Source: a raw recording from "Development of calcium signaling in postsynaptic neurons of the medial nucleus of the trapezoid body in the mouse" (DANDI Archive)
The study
The MNTB is an auditory brainstem relay of glycinergic neurons, each driven by a giant glutamatergic synapse, the calyx of Held. The authors image calcium in slices from mice aged one day to three weeks, spanning hearing onset (about day 12), while giving transmitter receptor agonists or trains of electrical stimuli.

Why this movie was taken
It is one of many recordings comparing calcium signalling across receptors and ages; it was not chosen for what it shows. NMDA, agonist of NMDA-type glutamate receptors, was applied to a slice from a female mouse at postnatal day 21; time and dose are not stored. Widefield GCaMP fluorescence brightens as calcium rises. Left: fluorescence, uncorrected for bleaching. Right: dF/F against the first 40 s, roughly corrected for bleaching by a linear fade (dark grey no change, black -4.1%, white +12.2%), with slight smoothing and no background subtraction. Motion is uncorrected: paired light and dark edges suggest movement, slowly darkening cells may be bleaching, and bands or uniform shifts may be optical. The clip runs 0 to 595 s in 100 frames, about 6 s apart (every second raw frame, pixels binned 4x4). Scale is not recorded; orientation may be rotated or mirrored.

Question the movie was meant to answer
Does calcium in MNTB neurons change when NMDA is applied at this age and, if so, when and in which cells?

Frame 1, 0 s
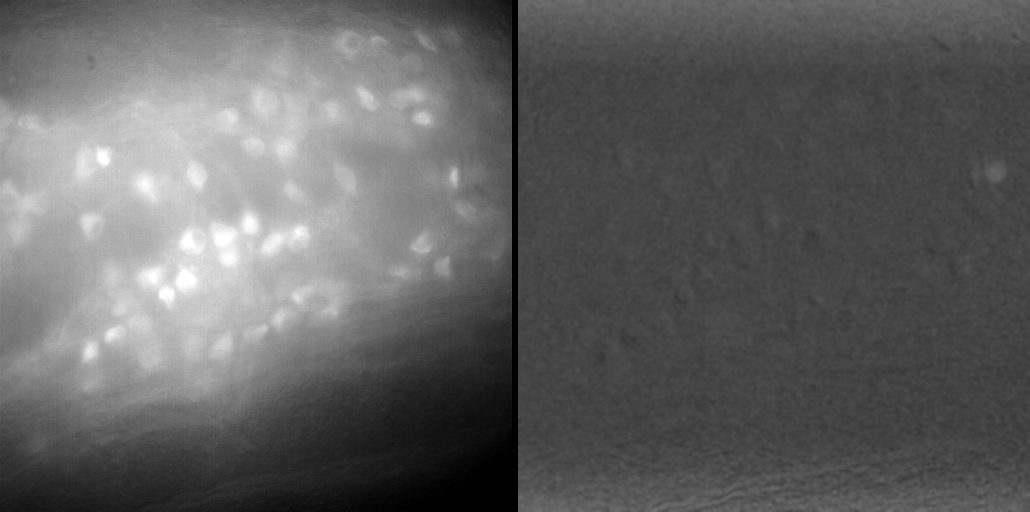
The MNTB's principal neurons are at rest here, before any visible NMDA response. These compact, round glycinergic cells each receive one calyx of Held, whose glutamate normally drives AMPA receptors fast enough to relay precisely timed spikes, which the neuron passes on as inhibition to other auditory nuclei. NMDA receptors add a slower, calcium-permeable current, but Mg2+ blocks it near resting potential. Other studies disagree on its fate: one reports that NMDA receptor expression falls as this synapse matures, another that its NMDA currents are maintained but become faster (both cited in PMC5541344). Applying NMDA at day 21 therefore asks whether enough receptors remain, on the soma or elsewhere, to raise calcium, either directly or by depolarizing the cell and opening voltage-gated calcium channels.

GCaMP fills dozens of somata scattered through the nucleus, and several show a dimmer interior, probably the nucleus excluding the sensor. The cells differ widely in brightness, which could reflect sensor expression, depth or resting calcium; the brightest are not necessarily the most active. Out-of-focus cells and neuropil likely supply much of the haze, diluting any somatic change. Nearly all somata sit at their baseline in dF/F. One round body at the nucleus edge, faintly visible in fluorescence beside a bright slender soma, stands slightly above its own early average. It could be a dim or deep neuron, but one frame cannot say why it is raised.

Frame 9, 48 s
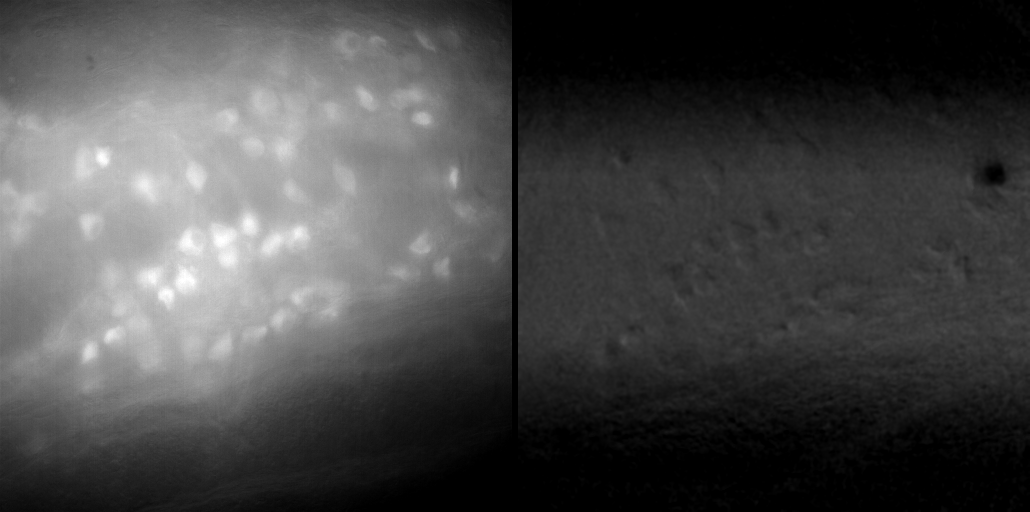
The principal neurons still show no NMDA response, but one cell at the nucleus edge abruptly loses its fluorescence. The faint round body seen there at first holds steady to 12 s, then drops about 4% against the surrounding tissue between 12 and 36 s and stays down. The bright slender soma touching it and other neighbours keep their signal, so a focus change or general bleaching explains this poorly. Pumps and exchangers clearing calcium would leave a dimmer cell, whereas this body is no longer recognizable. It has probably lost its soluble GCaMP through a leaking membrane, as damaged cells near a slice's cut surface may do. The drug time is unknown, so NMDA is not excluded, but nothing ties the loss to it.

Across the nucleus the other somata stay near baseline in dF/F, with only thin paired light and dark edges from slight slice movement. Either the agonist has not reached the tissue yet, or any receptor current is too small, or too blocked by Mg2+, to register. The dark bands along the field edges are straight and ignore anatomy, so they are optical.

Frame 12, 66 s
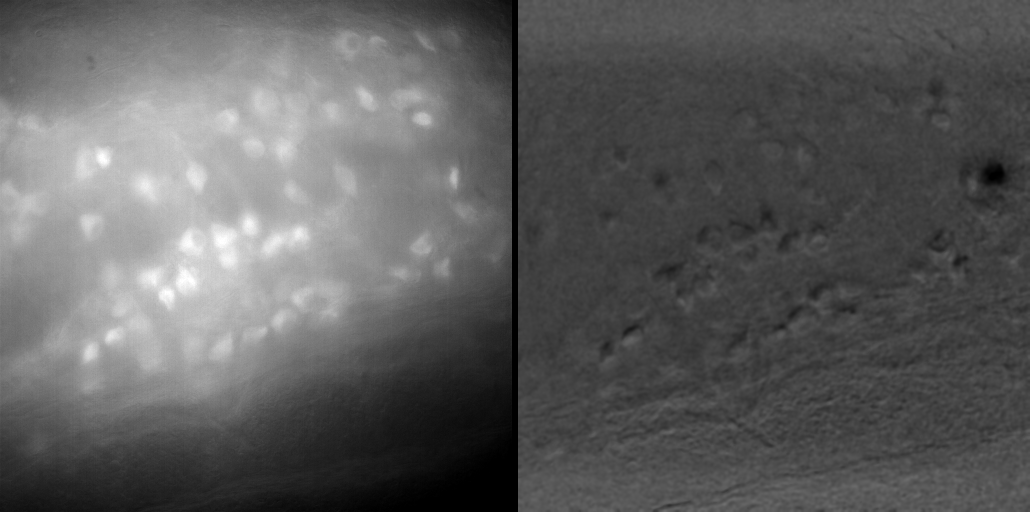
The principal neurons still show no calcium rise that can be attributed to NMDA. Their paired edges, dark on one flank and light on the opposite flank, strengthen gradually from 48 to 66 s and point the same way in cells across the nucleus. Calcium entering through NMDA receptors or voltage-gated channels should brighten whole somata, so this pattern fits the slice creeping together, so far by only a few per cent of a soma's width. Fine strands in the cell-poor margin, probably fibre tracts, gain similar relief. A few somata darken without a clear light partner, which could be bleaching or a focus change and is weak evidence for falling calcium.

The dark bands vanish between 54 and 60 s without picking out cells, so they are optical. The slow creep does not mark a solution switch either, and nothing here times NMDA's arrival. The body at the nucleus edge stays dark with no recovery, as expected if that cell has lost its sensor rather than cleared its calcium.

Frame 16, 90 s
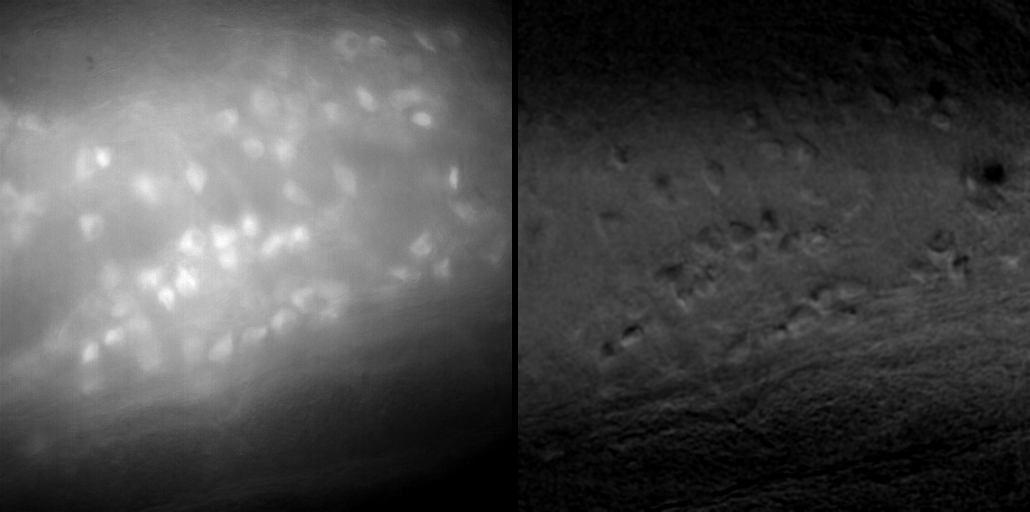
The MNTB neurons still show no calcium rise that can be attributed to NMDA: 90 s into the recording, no soma has brightened convincingly as a whole. The same somata keep their paired dark and light flanks, which grow slightly stronger, as expected if the slice goes on creeping rather than if channels open.

The one abrupt change is not cellular. Between 84 and 90 s two straight bands along opposite edges of the field darken by up to about 5%, while the strip between them stays constant. The bands cross cell bodies, fibres and cell-poor tissue alike and take the same fraction from bright and dim tissue. Falling calcium would follow cells or fibres, and a loss of stray background light would take a larger fraction from dim tissue. A brief change in illumination or camera exposure fits best. The silence of the neurons cannot yet separate late drug arrival from Mg2+ block or few remaining NMDA receptors.

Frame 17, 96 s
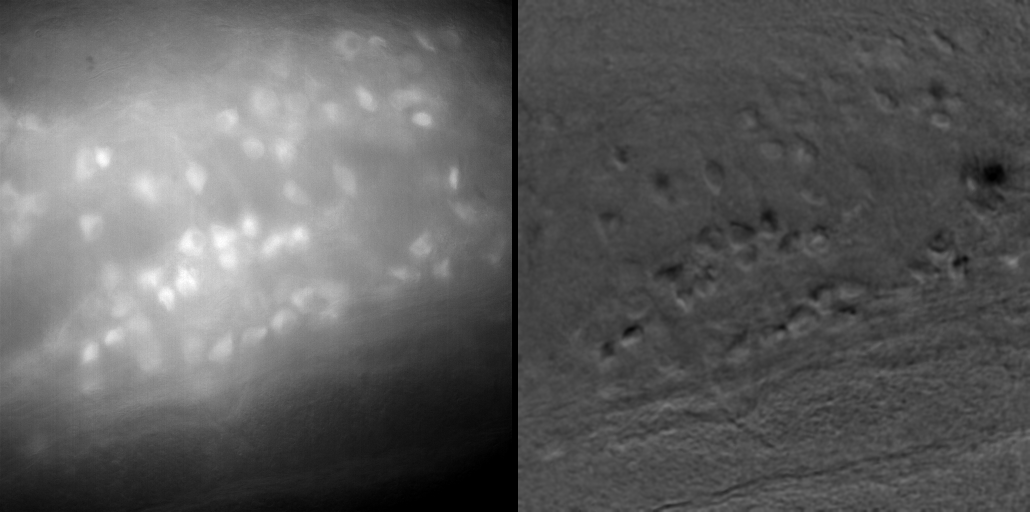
The MNTB neurons remain without a clear NMDA response at 96 s. Their somata keep essentially the same paired dark and light flanks, and none brightens convincingly as a whole within this step, so NMDA receptors and voltage-gated channels are not yet admitting enough calcium to register across the nucleus.

The dark bands along both field edges return to about their early baseline within this one 6 s step, while the somata hardly change. The recovery, like the fall, is the same fraction in bright and dim tissue and follows straight lines rather than anatomy, so it is optical. It is not a drug response, because it only cancels the preceding dip. A few somata stay darker without a clear light partner, still more likely through bleaching or focus than falling calcium.

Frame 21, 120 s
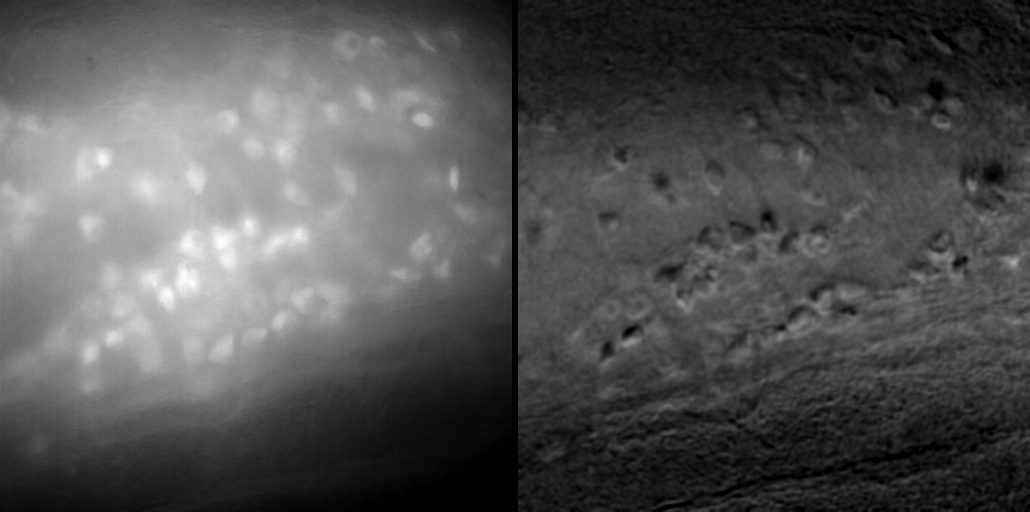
Two neighbouring MNTB neurons come to look like rings between 102 and 120 s, but this is probably not calcium. Their rims grow clearer around sensor-poor nuclei while their mean brightness stays within a few tenths of a per cent of the surrounding tissue. Cells coming into better focus as the slice shifts would look like this; calcium filling the cytoplasm should lift the whole soma's average. One soma at the nucleus edge does brighten as a whole, by about 1% between roughly 80 and 100 s. That is a weak, isolated candidate for calcium entry, and most other cells still show only deeper dark and light flanks.

The haze between cells lightens by about 1% at 114 s, in bright and dim tissue alike, so a small change in illumination explains it at least as well as neuropil calcium. At 120 s the straight bands along both field edges darken again by about 5%, and as at 90 s this is optical.

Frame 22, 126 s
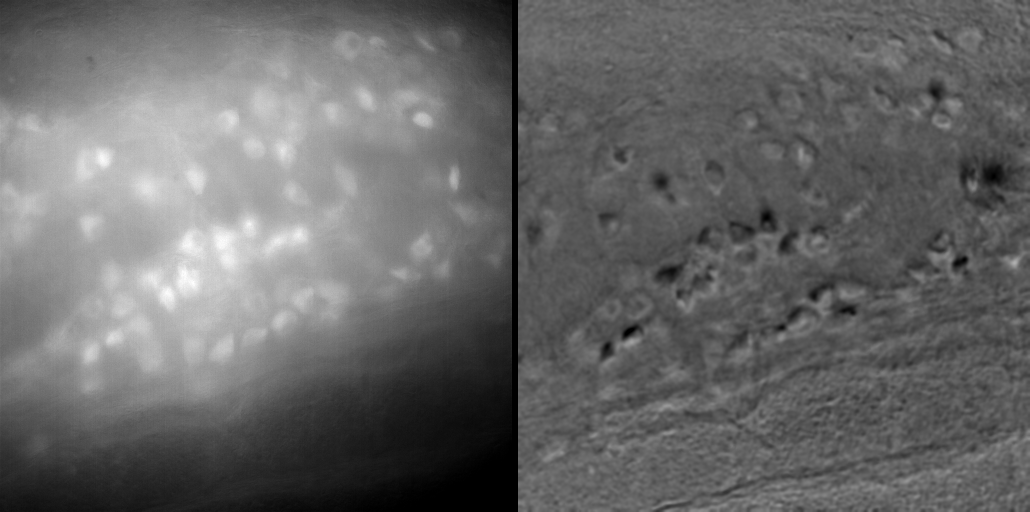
The MNTB neurons still show no clear NMDA response at 126 s. The two neighbouring somata with faint light rings keep them, but their mean brightness does not climb and no further cells join them. A sustained receptor current balanced by extrusion could in principle hold such a plateau, yet a lasting focus change is more likely, because only the rims have sharpened. Other somata keep their dark and light flanks, as displaced cells would.

The bands along both field edges recover within this 6 s step, repeating the optical dip and return seen at 90 to 96 s. The haze between somata holds the small lift it gained by 114 s and neither climbs nor falls, so one step cannot say whether any neuropil calcium is building. Late drug arrival, Mg2+ block and sparse receptors all remain possible.

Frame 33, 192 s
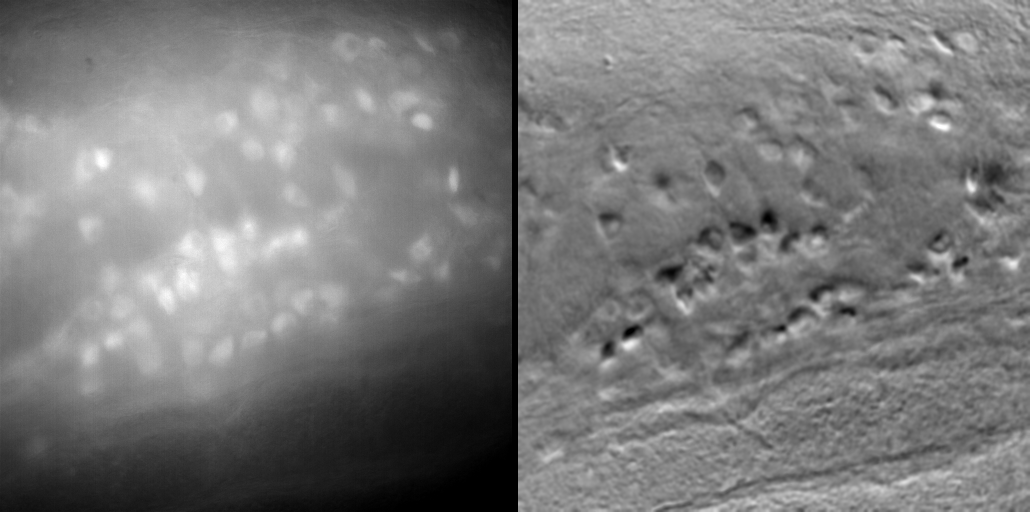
Several MNTB neurons now brighten as whole somata, the first convincing calcium rises in the recording. Between about 150 and 174 s three cells in well-separated parts of the nucleus each gain 1.5 to 2% over the tissue around them: a broad soma in the small group at one end, the slender soma beside the cell that lost its sensor, and a bright soma toward the opposite end. The rises begin within about 6 to 12 s of each other and cover whole cells rather than one flank, so slice displacement explains them poorly. All three hold to 192 s. A fourth, blurred soma rises more weakly to a peak at 180 s and is already falling. Scattered cells starting together fit agonist arriving, with calcium entering through NMDA receptors or voltage-gated channels; without the drug time this stays an inference. Haze dilutes these signals, so the true somatic changes are larger.

Most somata gain only stronger flanks as the slice keeps creeping. The haze rises to about 3% in dF/F, but its raw fluorescence only holds level and does so in bright and dim tissue alike, so uneven bleaching or illumination can account for it.

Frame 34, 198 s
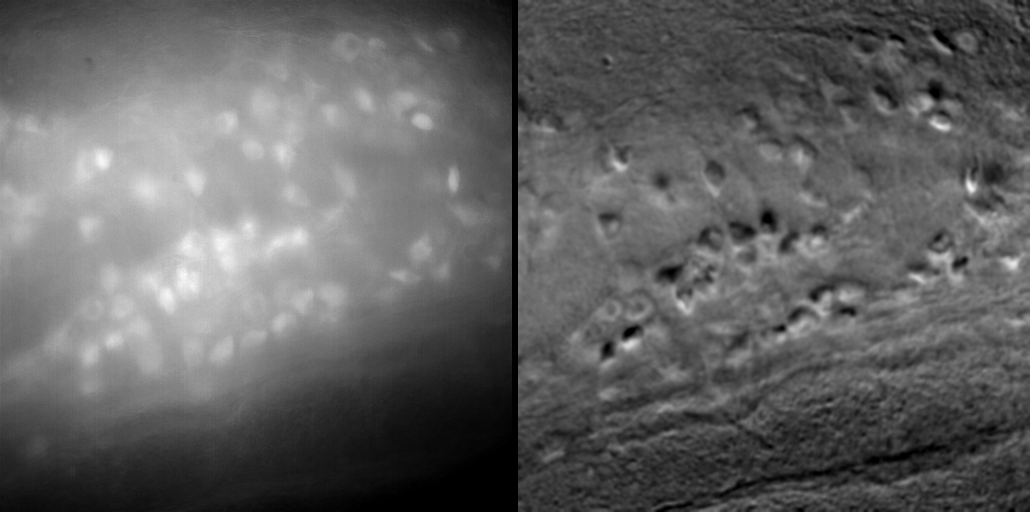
The MNTB neurons that brightened as whole cells have begun to part company by 198 s. The broad soma in the small group at one end and the slender soma at the nucleus edge hold their gain over the tissue around them, while the bright soma toward the opposite end falls back by about a third. Pumps and exchangers clearing calcium could explain that fall, and continued entry balanced by extrusion could explain the plateaus. The weak fourth cell is back near its starting level. No new soma brightens in this step, and the other cells keep their paired flanks.

The straight bands along both field edges darken by about 5 to 6% in this one step. They make the responding soma near the field edge look dimmer in dF/F, but only together with everything around it, so its calcium has not visibly fallen.

Two neighbouring somata carry faint light rings at both times without gaining in mean brightness, so a lasting focus change still explains them best.

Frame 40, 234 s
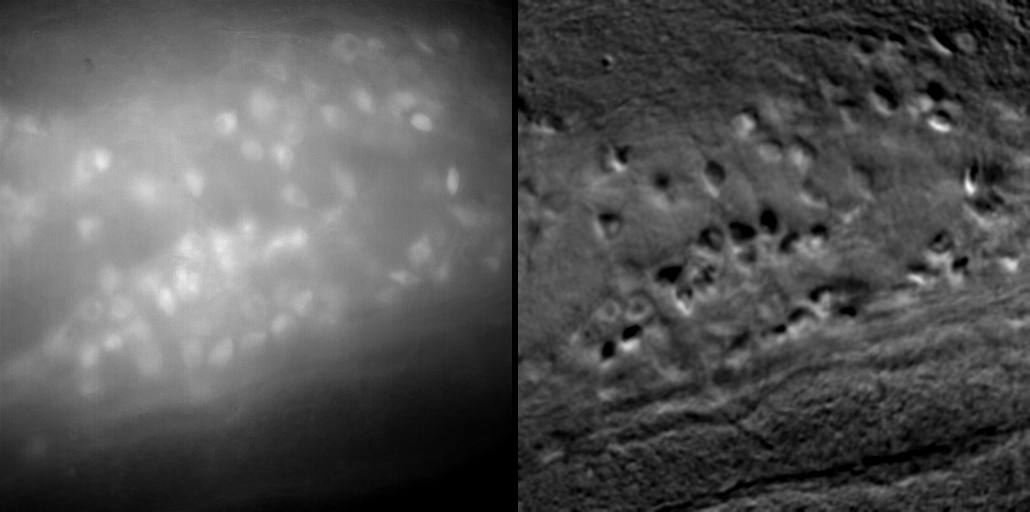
One MNTB neuron now gives the clearest calcium rise so far. Its soma, near one margin of the nucleus and away from the dense cluster, starts to lighten at 216 s, peaks at 222 s about 4% above its surroundings, and is fading by 234 s. Its own signal over the local haze grows by roughly half. Calcium probably entered through NMDA receptors or voltage-gated channels, and pumps and exchangers would now be clearing it. A larger, blurred soma close by begins to rise as this one fades and has gained about 1% by 234 s. The two steadily raised cells keep their plateaus, while the bright soma at the other end has almost returned to its starting level. Neurons are therefore responding one by one rather than together.

On the opposite margin a large, rounded soma that had brightened steadily to about 3% above baseline collapses after 222 s, losing over 4% in 12 s, while its neighbours hold. A local loss this fast probably means that the cell's membrane has failed and soluble GCaMP is escaping, rather than calcium being extruded.

Most other somata only deepen their flanks while the haze dims.

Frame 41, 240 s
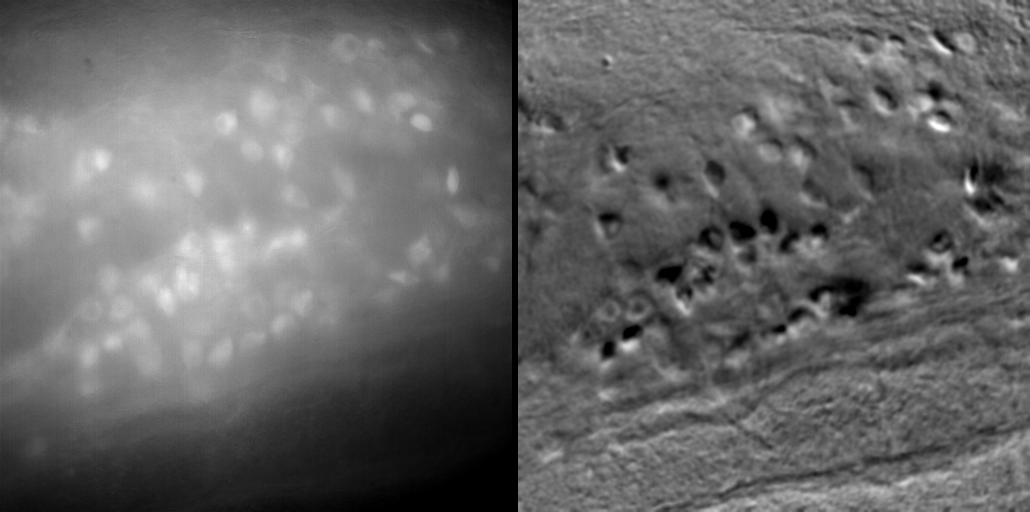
Two opposite changes continue in single neurons. At the nucleus margin beside the main cluster, the soma that began to collapse after 222 s loses a further 1.6% in this step, and its rounded body is dissolving into a dark smear wider than one cell body. Nearby somata hardly change, so neither the shared slice shift nor a focus change of the field explains it. Falling calcium alone should leave a dim cell behind; the fading of the whole body fits escape of soluble sensor through a failed membrane better. NMDA overload could cause this, but so could earlier slicing damage.

On the other margin, the blurred soma next to the recent responder climbs to its peak, about 2% above where it began, as that responder goes on fading. One cell rising while its neighbour clears its calcium again points to staggered responses rather than a synchronous, nucleus-wide one.

The edge bands jump back by about 5%, which is optical, while the haze between somata hardly changes, so dendritic calcium gives no visible signal here.

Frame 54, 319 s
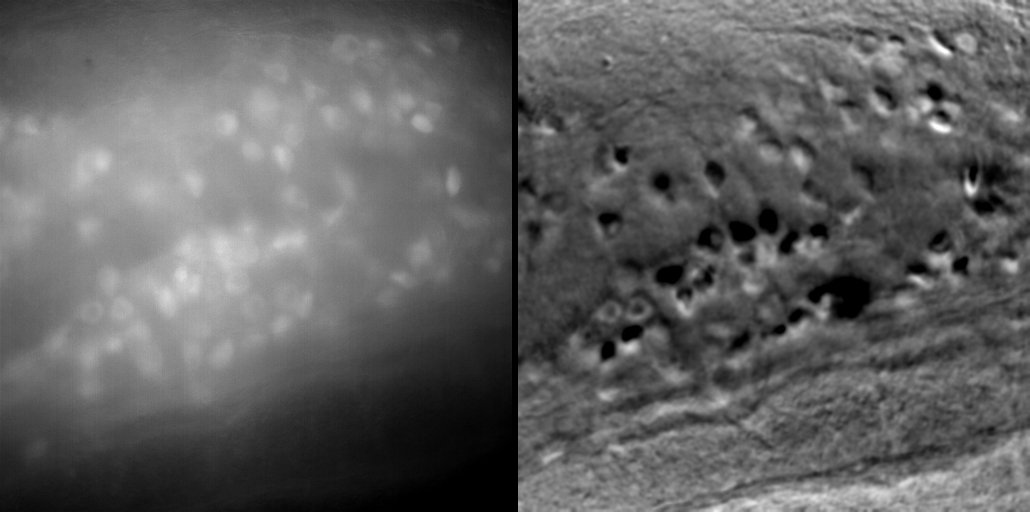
Three more MNTB neurons brighten in turn. A slender soma at the far margin jumps by about 2.3% within one step at 258 s and has mostly decayed by 282 s. In the main cluster, a soma-sized patch climbs nearly 4% between 258 and 276 s, then loses half of that by 313 s and settles above its earlier level. A round soma next to it starts upward near 288 s and is still about 2% higher at 319 s. Each change fills a whole cell body while neighbouring flanks stay put, so calcium entry fits better than a slice shift; part of the patch's lasting gain may be a deeper cell coming into focus. The blurred responder at the other margin returns close to its start by 300 s, and the lone soma settles slightly above its own, as pumps and exchangers would achieve. Cells firing their rises tens of seconds apart could reflect uneven drug access, receptor number or threshold.

The dark smear reaches its floor by about 270 s and never recovers, as expected after sensor loss. Between 307 and 319 s bright and dim tissue dim by nearly the same 2 to 2.5%, so that drop is mainly light.

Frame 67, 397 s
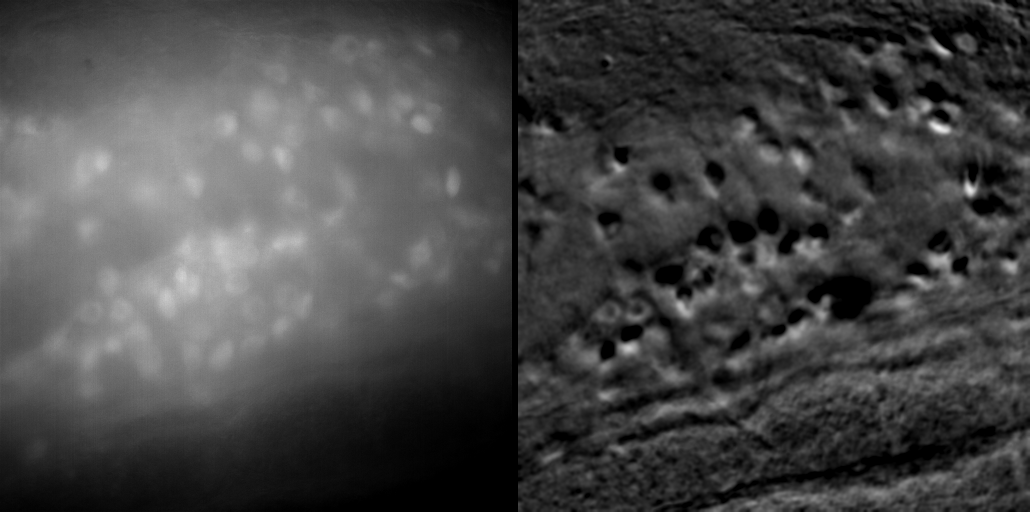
The MNTB neurons add no new calcium rise between 319 and 397 s, but one response is sustained. The round soma in the main cluster that rose last holds its full gain to about 360 s and has barely begun to fall by 397 s, and the patch beside it also stays raised. Lasting calcium entry balanced by extrusion would do this, although slow focus drift could help to hold the patch's signal. Responders elsewhere have recovered or continue to decline slowly: the lone soma is steady near its starting level, and the two cells raised since about 160 s have lost more than half their gain.

The two ringed somata and the dark smear keep their patterns, as lasting focus and sensor loss would predict. The darkest cells sit near the bottom of the dF/F range, so further falls there could be hidden.

The haze rises by nearly 2% to 355 s and falls back below its start by 379 s, in bright and dim tissue alike, so changing illumination is likely. The edge bands that darken at 397 s are the familiar optical dip.

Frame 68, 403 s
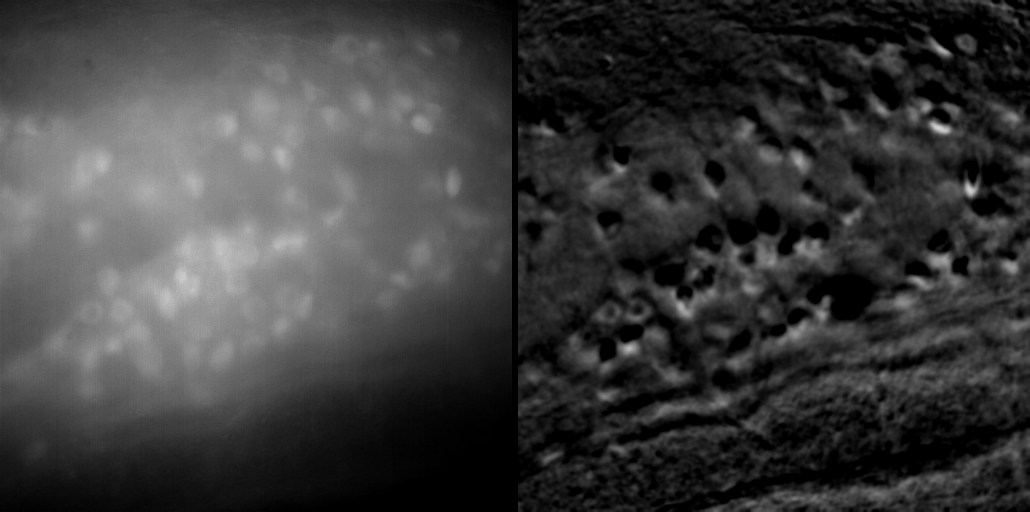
The MNTB neurons show no calcium rise in this 6 s step. No soma brightens as a whole; the displaced flanks, the two ringed somata and the dark smear keep their shapes. The raised soma in the main cluster and the patch beside it hold their gain over the tissue around them, so whatever calcium entry sustains them has not visibly changed.

The field dims instead. The haze, the responding somata and the unresponsive ones all lose about the same 1 to 1.5% at once, and the edge bands deepen further. A fall shared in this way by cells and neuropil is best read as a loss of excitation light, not as calcium leaving every compartment together. Stray background light would have taken proportionally less from bright somata, which is not seen. More somata now lie near the bottom of the dF/F range, where a small rise could be missed.

